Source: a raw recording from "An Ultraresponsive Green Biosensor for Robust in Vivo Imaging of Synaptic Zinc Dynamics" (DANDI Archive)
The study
Many cortical synapses release zinc with glutamate. The authors express hpGRISZ, a green zinc sensor, by virus in mouse auditory cortex neurons and test whether it can report sound-evoked synaptic zinc in vivo, before and after infusing the zinc chelator ZX1 or artificial cerebrospinal fluid (ACSF).

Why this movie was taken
It is one ACSF control recording among several mice given ACSF or ZX1. Wide-field view of right auditory cortex, female C57BL/6J mouse SY0528, P39. Top row: before infusion (mean of 26 trials); bottom: after (28 trials, begun 156 min after the top row's ended). Left: fluorescence, contrast set separately per row, so brightness is not comparable. Right: dF/F against the 1 s before sound, black -0.6%, grey none, white +0.6%; middle half of trials averaged per pixel, smoothed, dim pixels damped. hpGRISZ brightens with extracellular zinc, but bleaching, movement, stray light and blood flow are uncorrected. Broadband sound (6-64 kHz, 60 or 70 dB pooled, 100 ms) starts at 1.5 s in both rows. Clip 0 to 8.4 s, about 0.1 s per frame (two averaged). Single trials are not visible. No scale given; view may be rotated or mirrored.

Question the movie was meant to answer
Does fluorescence change after the sound, where and when, and does this differ before and after ACSF infusion?

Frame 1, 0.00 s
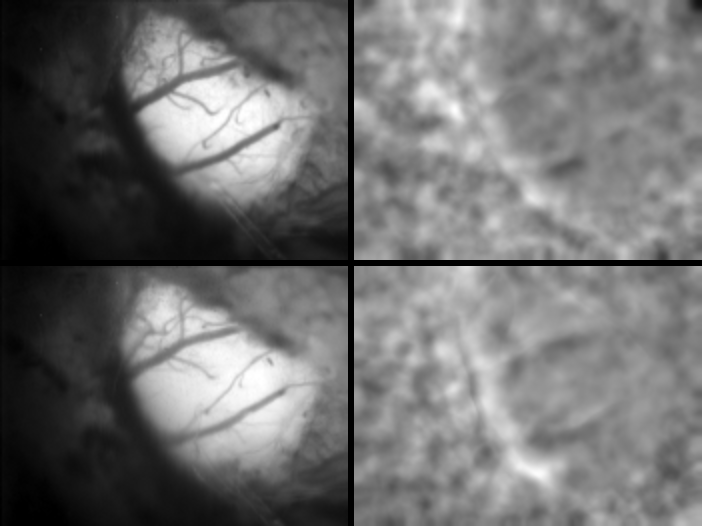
Neurons of the right auditory cortex carry hpGRISZ, probably displayed on their outer membranes, where it can sense zinc in the extracellular space. From other work, many cortical glutamatergic neurons load zinc into synaptic vesicles through the transporter ZnT3 and release it with glutamate; zinc then tunes NMDA and AMPA receptors and so the gain of sound responses. Intracortical synapses are a major source, but some auditory thalamic neurons, mostly outside the ventral division, also release zinc onto this cortex, in layer 1 (PMC10256168), so a rise could come from either. The experiment asks whether a 100 ms broadband sound raises the signal, and whether ACSF, which should not chelate zinc, leaves that response intact.

The cortex is now in its pre-sound state, 1.5 s before onset. The exposed tissue fluoresces broadly, crossed by surface vessels whose haemoglobin absorbs light, and the main vessels are recognisable in both sessions, so the same territory is being compared. Most of this cortex sits near zero dF/F in both rows, with no focal activation. The departures follow the lower large vessel, both main vessels after infusion, and the window's margin, which suggests pulsation, slight brain movement or drift rather than zinc release.

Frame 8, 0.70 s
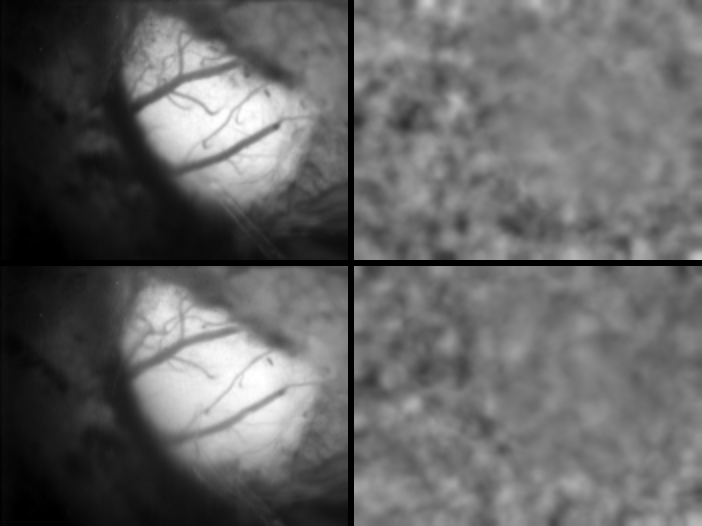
The cortex stays at rest, with no sign of zinc release in either session. What fades is the pattern along the window's margin and large vessels. It is strongest after infusion, weakens within about 0.2 s and is nearly gone by 0.5 s. A light band beside a dark one at the tissue edge and along a vessel is what a small displacement of sharp borders would produce, so the brain was probably settling from a slight shift near the start of each trial. Heartbeat pulsation, raised earlier, now looks less likely, because beats not locked to the trial should largely average out.

The recording has also entered the 0.5 to 1.5 s baseline, which pulls dF/F toward zero by definition, so the evenness is partly arithmetic and tonic extracellular zinc cannot be read from it. Still, the hpGRISZ-bright tissue flickers little, while the dim surroundings remain noisier, giving a quiet background for a sound response.

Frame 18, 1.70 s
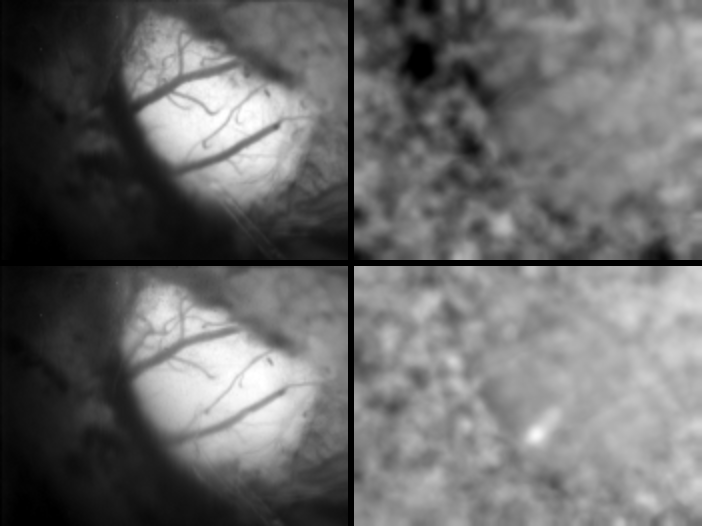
The cortex now shows its first change after the sound, about 0.2 s after onset, and so far only in the session after ACSF. There dF/F has climbed to about 0.2% in vessel-free tissue between the main vessels, starting within roughly 0.1 s of onset; before infusion the same tissue is still at zero. Vesicular zinc released by recruited synapses could raise hpGRISZ this quickly, but the dim tissue beyond the side opposite the window's margin rises even more, to about 0.3%, so scattered light, autofluorescence or another widespread change probably contributes.

After infusion only, a compact, elongated focus appears near the window's margin. It lies between the tip of a fine oblique vessel and the end of the lower large vessel. Local zinc release is possible, but the streak's alignment with the vessels makes slight displacement or a local vascular change plausible. Functional dilation usually develops later, and would darken rather than brighten. Before infusion, the upper vessel, the adjacent margin and the dim tissue outside it darken instead, which suggests movement or a brief light change. Whether a rise appears and persists in vessel-free tissue will be more informative.

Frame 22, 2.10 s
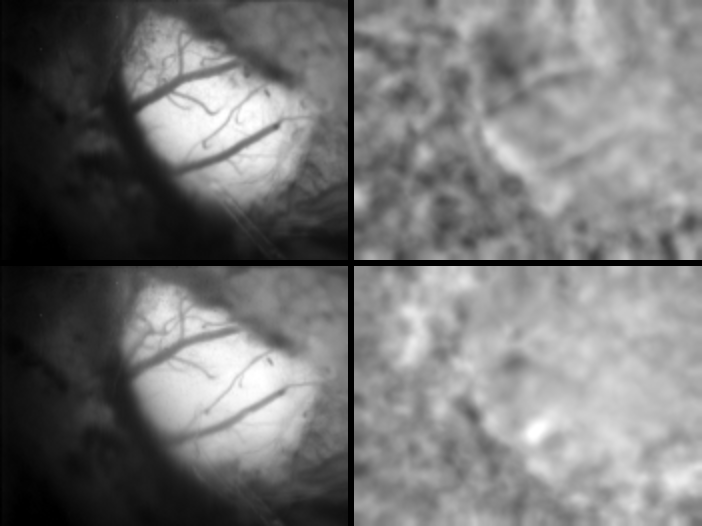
The cortex now holds a weak, widespread dF/F rise in both sessions, 0.3 to 0.6 s after sound onset, and it includes vessel-free tissue between the two main vessels. Before infusion the rise begins at about 1.8 s and reaches nearly 0.2%; after ACSF it reaches about 0.3%. The dim tissue beyond the opposite side rises too, but peaks at about 1.8 s and is already slipping back while the bright tissue stays at its peak. Two time courses argue against one global light change, yet they do not isolate zinc: sustained release from recruited synapses, slow zinc clearance and flavoprotein autofluorescence could all hold the bright tissue up.

Before infusion, movement probably intrudes from about 2.0 s: the window's margin brightens as a narrow band while both main vessels develop dark lines, the upper one with a light edge. A sound-evoked twitch could shift the brain this way; early vessel dilation could darken vessels but would not readily explain the margin.

The post-infusion focus fades at 1.8 s, then recovers in the same place. Its persistence makes chance noise unlikely, but its elongated shape and position among vessels leave zinc release unproven.

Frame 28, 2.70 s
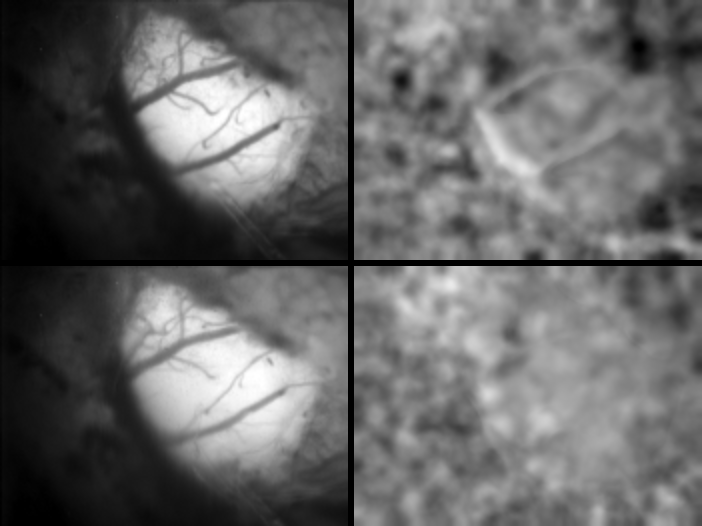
The auditory cortex is losing its weak post-sound rise 0.6 to 1.2 s after onset. Vessel-free tissue between the main vessels falls to around zero before infusion, and to about 0.1%, a third of its peak, after ACSF. Zinc clearance by diffusion and uptake could contribute, but increased blood volume, absorbing more light, would also lower the signal at about this delay. In another sensory cortex, uncorrected green autofluorescence likewise rises first and is below baseline by 2 s after stimulation starts (PMC5759369), so a rise and fall like this needs no zinc.

Before infusion, the window's margin stays bright, and light lines now run beside the dark ones along both main vessels. These paired edges favour a sustained brain shift. A dark streak along the fine oblique vessel, emerging from about 2.4 s, could be the same shift or dilation. Tissue beyond the opposite side has also dropped below zero since about 2.4 s, reaching -0.3% by 2.7 s; zinc release would not darken it.

After ACSF, the focus weakens from about 2.4 s and is barely visible in dF/F by 2.7 s, though fluorescence averaged over all trials still shows it, so trials probably differ. The margin brightens from about 2.3 to 2.6 s, so movement probably occurs in this session too, but the focus appeared well before that.

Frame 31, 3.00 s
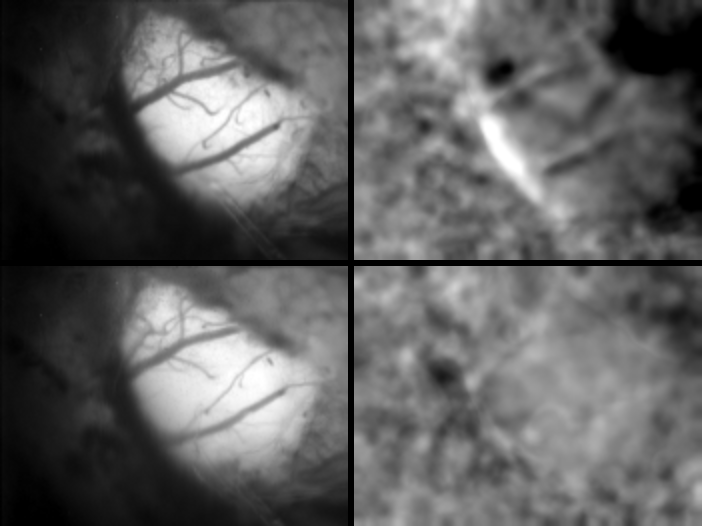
Before infusion, the auditory cortex is now dominated 1.2 to 1.5 s after onset by two processes: brain movement at the window's margin and, probably, a growing loss of light to blood. The margin at the roots of the main vessels brightens until it saturates, and the lower vessel carries a dark line beside a fading light edge; a small shift accounts for most of this local pattern. Tissue beyond the opposite side darkens past the display limit, to about -0.7%; that area is too broad for a simple edge displacement, so blood absorption, changing shadow or focus may contribute. The fine oblique vessel has also become distinctly darker than the tissue on either side, which is what dilation of a surface arteriole would produce. Tissue between the vessels dims further, to about -0.1%.

After ACSF, the margin brightens only briefly at 2.8 s, and vessel-free tissue holds at about 0.1%. Lingering zinc could explain that remainder, but the sessions' difference cannot be credited to ACSF or zinc while movement and blood signals differ this much.

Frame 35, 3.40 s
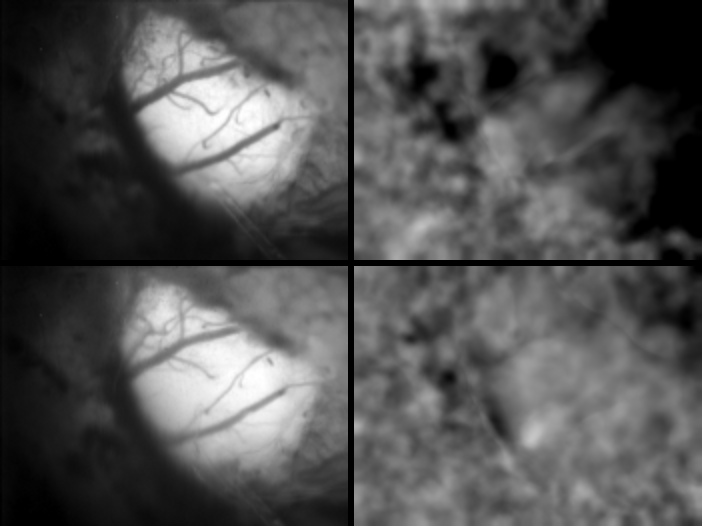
Before infusion, movement at the auditory cortex's margin subsides 1.5 to 1.9 s after onset while the darkening keeps growing. The bright band at the margin collapses by 3.2 s, and the dark line along the lower vessel fades; a reversal within about 0.2 s fits brain movement, not zinc clearance. Yet the darkening beyond the opposite side keeps spreading toward the bright tissue, where vessel-free areas reach about -0.3%. The separation of these changes means that one tilt cannot explain both. The fine oblique vessel keeps darkening, about twice as much as the tissue beside it, while the large lower vessel does not; surface arterioles dilate after sensory stimulation (PMC8270975), so arteriolar dilation with more blood in the tissue is now the leading reading, with shadow or focus still possible.

After ACSF, the focus returns at 3.2 s near the root of the lower vessel, about where the earlier one lay. By 3.4 s a dark strip and a thin light line follow the adjacent margin. These paired edges show some displacement, but a shift of the vessel edges does not reproduce the focus itself, so its source stays open. Vessel-free tissue between the main vessels has meanwhile returned to zero, so no lingering zinc is evident.

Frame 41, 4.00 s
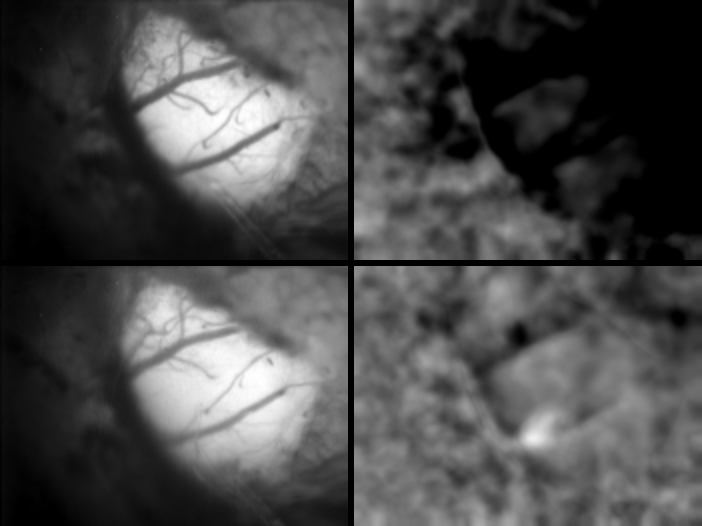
Before infusion, blood is probably a major source of the signal loss across the auditory cortex 1.9 to 2.5 s after onset. Darkening runs down the fine oblique vessel and, from about 3.5 s, along its faint curved continuation to the lower vessel's root; a second dark band covers the fine branches beside the upper vessel. The oblique vessel reaches about -1%, twice the loss in vessel-free tissue, whereas the large lower vessel shows no clear lasting excess over its surroundings. Thin vessels darkening more than a large one is what arteriolar dilation would give if the large ones are veins. By 4.0 s close to half of the bright tissue is past the display limit and the rest lies well below zero. A thin light line at the margin suggests that movement still contributes; bleaching alone would not follow vessels.

After ACSF, tissue between the vessels also dips, to only about -0.1% near 3.8 s, so a weaker version of the same loss may be present. The focus strengthens to near saturation on the very vessel segment that darkened before infusion, which favours a local fall in blood absorption or a local vessel movement over zinc. The margin's dark strip peaks around 3.8 s, then gives way to a light line while the focus persists, and dark lines emerge along both main vessels.

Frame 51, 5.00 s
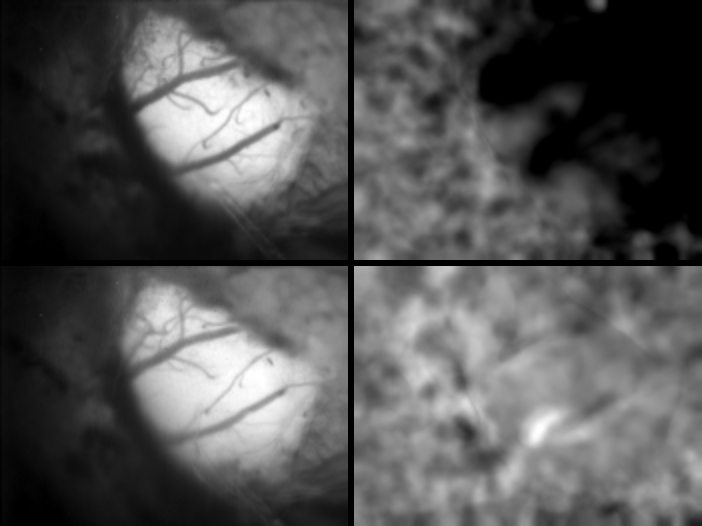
Before infusion, most of the auditory cortex sits at its lowest level 2.5 to 3.5 s after onset, and only the tissue next to the window's margin has begun to recover. That tissue regains about a third of its loss by 5.0 s, while tissue farther in stays near -0.5% and the oblique vessel with its continuation to the lower vessel's root stays near -1%. Sustained arteriolar dilation with raised blood volume could hold this pattern; the light line that flashes along the margin at 4.8 s shows that movement continues, and the deepest darkness, beyond the opposite side, may also involve shadow or focus.

After ACSF, vessel-free tissue rebounds from its shallow dip to zero or slightly above by 4.5 s, together with the dim tissue beyond the opposite side. A rise, dip and rebound shared this widely fits blood volume better than zinc. The focus is strongest from about 4.2 to 4.6 s, then narrows into a streak on the oblique vessel's lower continuation, beside dark and light lines along the lower vessel. Its long duration and confinement to one vessel segment point to a local fall in blood absorption, or local movement of that vessel, rather than synaptic zinc. The upper vessel's dark line fades.

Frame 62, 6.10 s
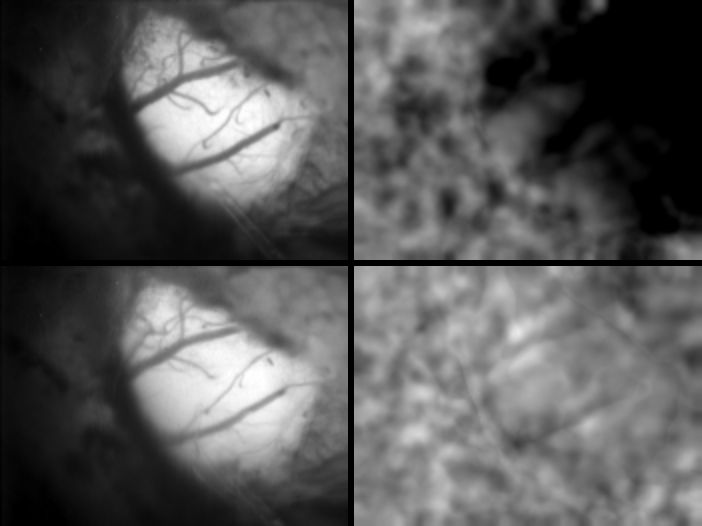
After ACSF, the focus at the lower vessel's root vanishes and then reverses 3.5 to 4.6 s after onset. It shrinks as bright patches flash along the adjacent margin at 5.2 s, is gone by 5.4 s, and gives way to a dark patch that is strongest between 5.5 and 5.9 s and weaker by 6.1 s. Zinc clearance should return hpGRISZ toward baseline, not carry it below. From 5.5 s a small shift of the vessel and margin edges accounts for about half or more of the local pattern, whereas it explained little of the focus while that lasted; the reversal therefore probably reflects displacement, perhaps added to a local refilling of the vessel segment. The upper vessel meanwhile gains a dark line flanked by light bands, another sign of shifting edges. Vessel-free tissue near the margin stays slightly raised, but tissue farther in is at zero, so lingering zinc is hard to support.

Before infusion, recovery is slow. Tissue between the vessels stays near -0.5%, the oblique vessel near -1%, and the upper vessel's root lightens a little, while tissue toward the opposite side stays dark. Lasting blood absorption, shadow or focus change could hold it there, while a brief bright line along the margin at 5.7 s shows that movement recurs.

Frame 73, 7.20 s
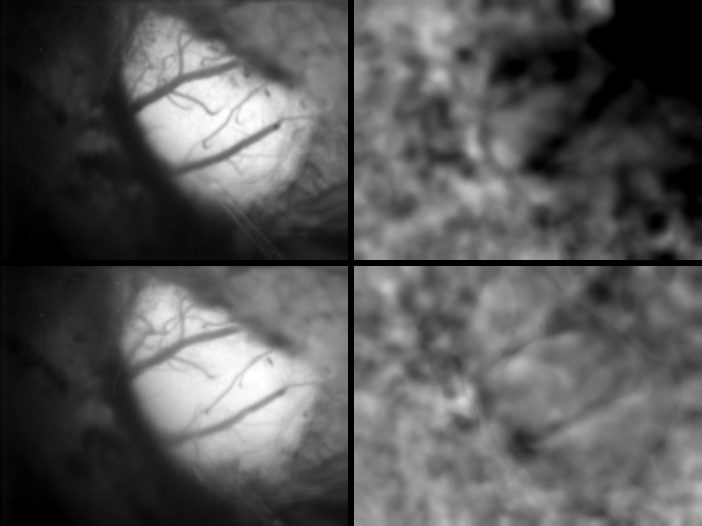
Before infusion, the auditory cortex resumes recovering 4.6 to 5.7 s after sound onset, now reaching the side opposite the window's margin. Tissue around the far end of the lower vessel begins to leave the display limit at 6.6 s, darkens again briefly, then lightens through 7.2 s, and vessel-free tissue between the main vessels rises from about -0.45% to -0.4%. The fine oblique vessel and the branches beside the upper vessel remain dark after much of the neighbouring tissue has lightened. Slowly falling blood volume, with arterioles still wide, fits this vessel-centred remainder, and recovery rules out bleaching alone, but changing shadow or focus could still contribute, especially in the far corner, which stays saturated.

After ACSF, the brain probably keeps moving: a dark strip along the margin appears at 6.3, 6.6 and 7.0 s and weakens in between. The strongest, at 7.0 s, shrinks by 7.2 s to a patch at the lower vessel's root, as a dark line with a light edge follows that vessel. Zinc clearance would not come and go this way. Tissue between the vessels stays near zero, with no new zinc-like rise.

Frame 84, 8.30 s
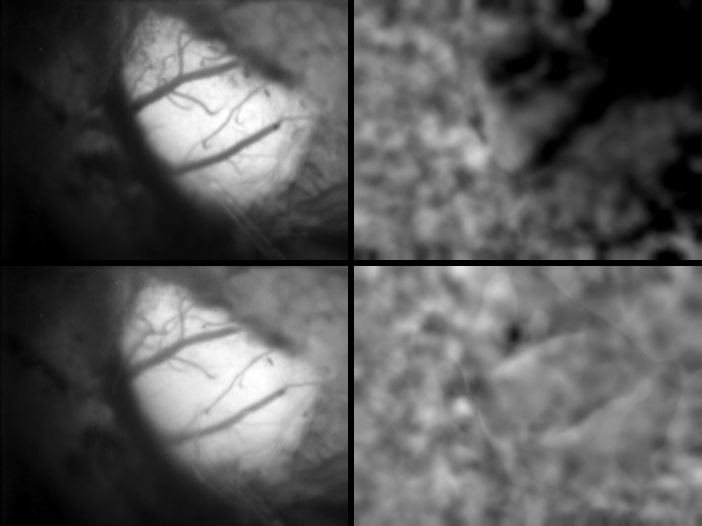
Before infusion, the auditory cortex has not returned to baseline 5.7 to 6.8 s after sound onset, and its recovery has stalled. Tissue between the vessels stays near -0.4%, the far corner stays saturated, and the fine oblique vessel holds near -0.8%, showing by 8.3 s as a nearly continuous dark band that runs down to the lower vessel's root. A steady excess on this vessel fits arterioles that have not yet returned to their resting width, but fine light edges near the upper vessel's root at 8.1 s point to added movement, so blood volume alone looks too simple.

After ACSF, the margin's dark strip returns strongly at 7.3 s and again at 7.8 s, then gives way to a thin light line by 8.3 s, as light bands border both main vessels. This reversal fits displacement. Tissue between the vessels is now close to zero.

The early rise, within the first 0.6 s, remains the best zinc candidate. It was still present after ACSF, as expected if ACSF does not chelate zinc, but its larger size cannot be credited to infusion.

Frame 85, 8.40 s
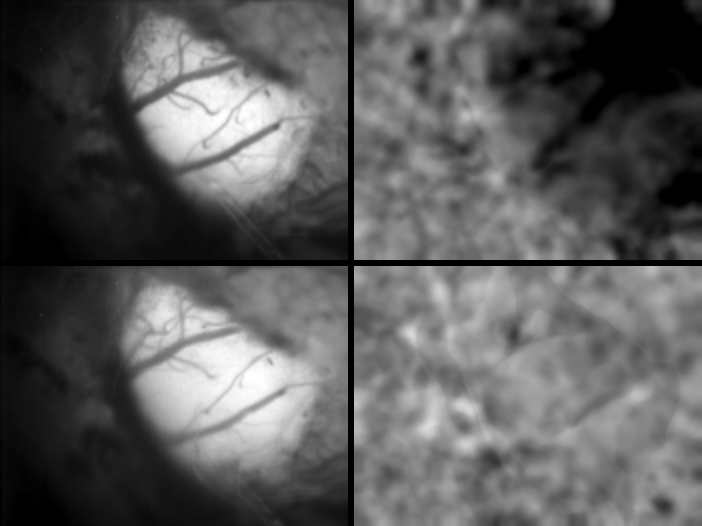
The auditory cortex shows no new zinc-like response in the last 0.1 s, ending 6.9 s after sound onset. Before infusion, the nearly continuous dark band along the oblique vessel breaks up and forks near the lower vessel's root. Vessel diameter and blood volume would not normally change that fast, so slight brain movement or residual noise probably sets this flicker, over a slower absorption, shadow or focus change that still holds the far corner past the display limit and vessel-free tissue near -0.4%.

After ACSF, the light band along the upper vessel thins, and the lower vessel's band narrows to a small bright streak at its far end, beside a dark line. These paired edges again fit displacement rather than synaptic release. Tissue between the vessels stays near zero, so no lasting zinc elevation is evident there, although uncorrected bleaching or blood absorption could mask a small one.

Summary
Neurons of mouse auditory cortex display hpGRISZ, which brightens when extracellular zinc rises. In other work, synapses here release zinc with glutamate, tuning receptor gain; diffusion and uptake then clear it. Here the cortex stayed without focal activation until sound at 1.5 s, apart from early movement-like patterns at vessels and margin. A weak, broad rise followed, within about 0.1 s of onset after ACSF (peak 0.3%) and from 1.8 s before infusion (peak nearly 0.2%), in vessel-free tissue and also beyond the window. It was gone by about 2.8 s before infusion and 3.4 s after. Before infusion, darkening from about 2.4 s spread from the side opposite the margin and along a fine oblique vessel and other fine branches, took vessel-free tissue to about -0.5% from 4 to 5 s and recovered little by 8.4 s. Arteriolar dilation with raised blood volume is the likeliest main cause, with movement, shadow or focus added. After ACSF, tissue dipped only to -0.1% near 3.8 s and rebounded. A focus on the oblique vessel's lower continuation appeared at 1.7 s, weakened around 2.7 to 3.1 s, was strongest near 4.4 s and reversed by 5.5 s, favouring a local vascular or movement effect.

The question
The movie answers partly. Fluorescence changes after sound in both sessions: vessel-free tissue between the main vessels is raised at 1.8 to 2.2 s, the best zinc candidate. The sessions then diverge. The pre-infusion cortex falls strongly below baseline and is still near -0.4% at 8.4 s, whereas after ACSF the same tissue dips slightly and returns to zero, with shifting signals along vessels and margin. An early rise surviving ACSF fits an infusion that does not chelate zinc. However, the rise extends to dim tissue outside the window, and another ACSF mouse in the set shows no clear rise of this kind in its brightest tissue in either session. Movement, blood, autofluorescence and stray light are not separated from zinc, so neither a zinc origin nor an ACSF effect is established by one mouse.

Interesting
1. The late darkening is deep before infusion and largely absent after ACSF. In four other mice of the set the bright tissue never averaged below about -0.4%, so this first session looks unusual rather than the second. A sound-evoked blood response, arousal, body movement or a change of shadow may have been stronger then. I am confident of the difference but not its cause. Haemoglobin-sensitive reflectance imaging with body and pupil video would test this, including in mice given no infusion.

2. The early rise is broad rather than confined to a spot. A broadband sound may recruit zinc-releasing synapses across the frequency map, but autofluorescence or scattered light could also spread it. Confidence is low. Pure tones should shift the rise if it follows the map; ZnT3-knockout mice and a zinc-insensitive sensor would test its zinc origin.

3. The vessel segment that darkens most before infusion, the oblique vessel's continuation to the lower vessel's root, is the one that brightens after ACSF. It may have dilated after sound in the first session and narrowed in the second, but local movement or a change of focus could imitate that. Confidence is moderate in the location and low in the cause. Vessel diameters measured by two-photon imaging with a plasma dye would decide.

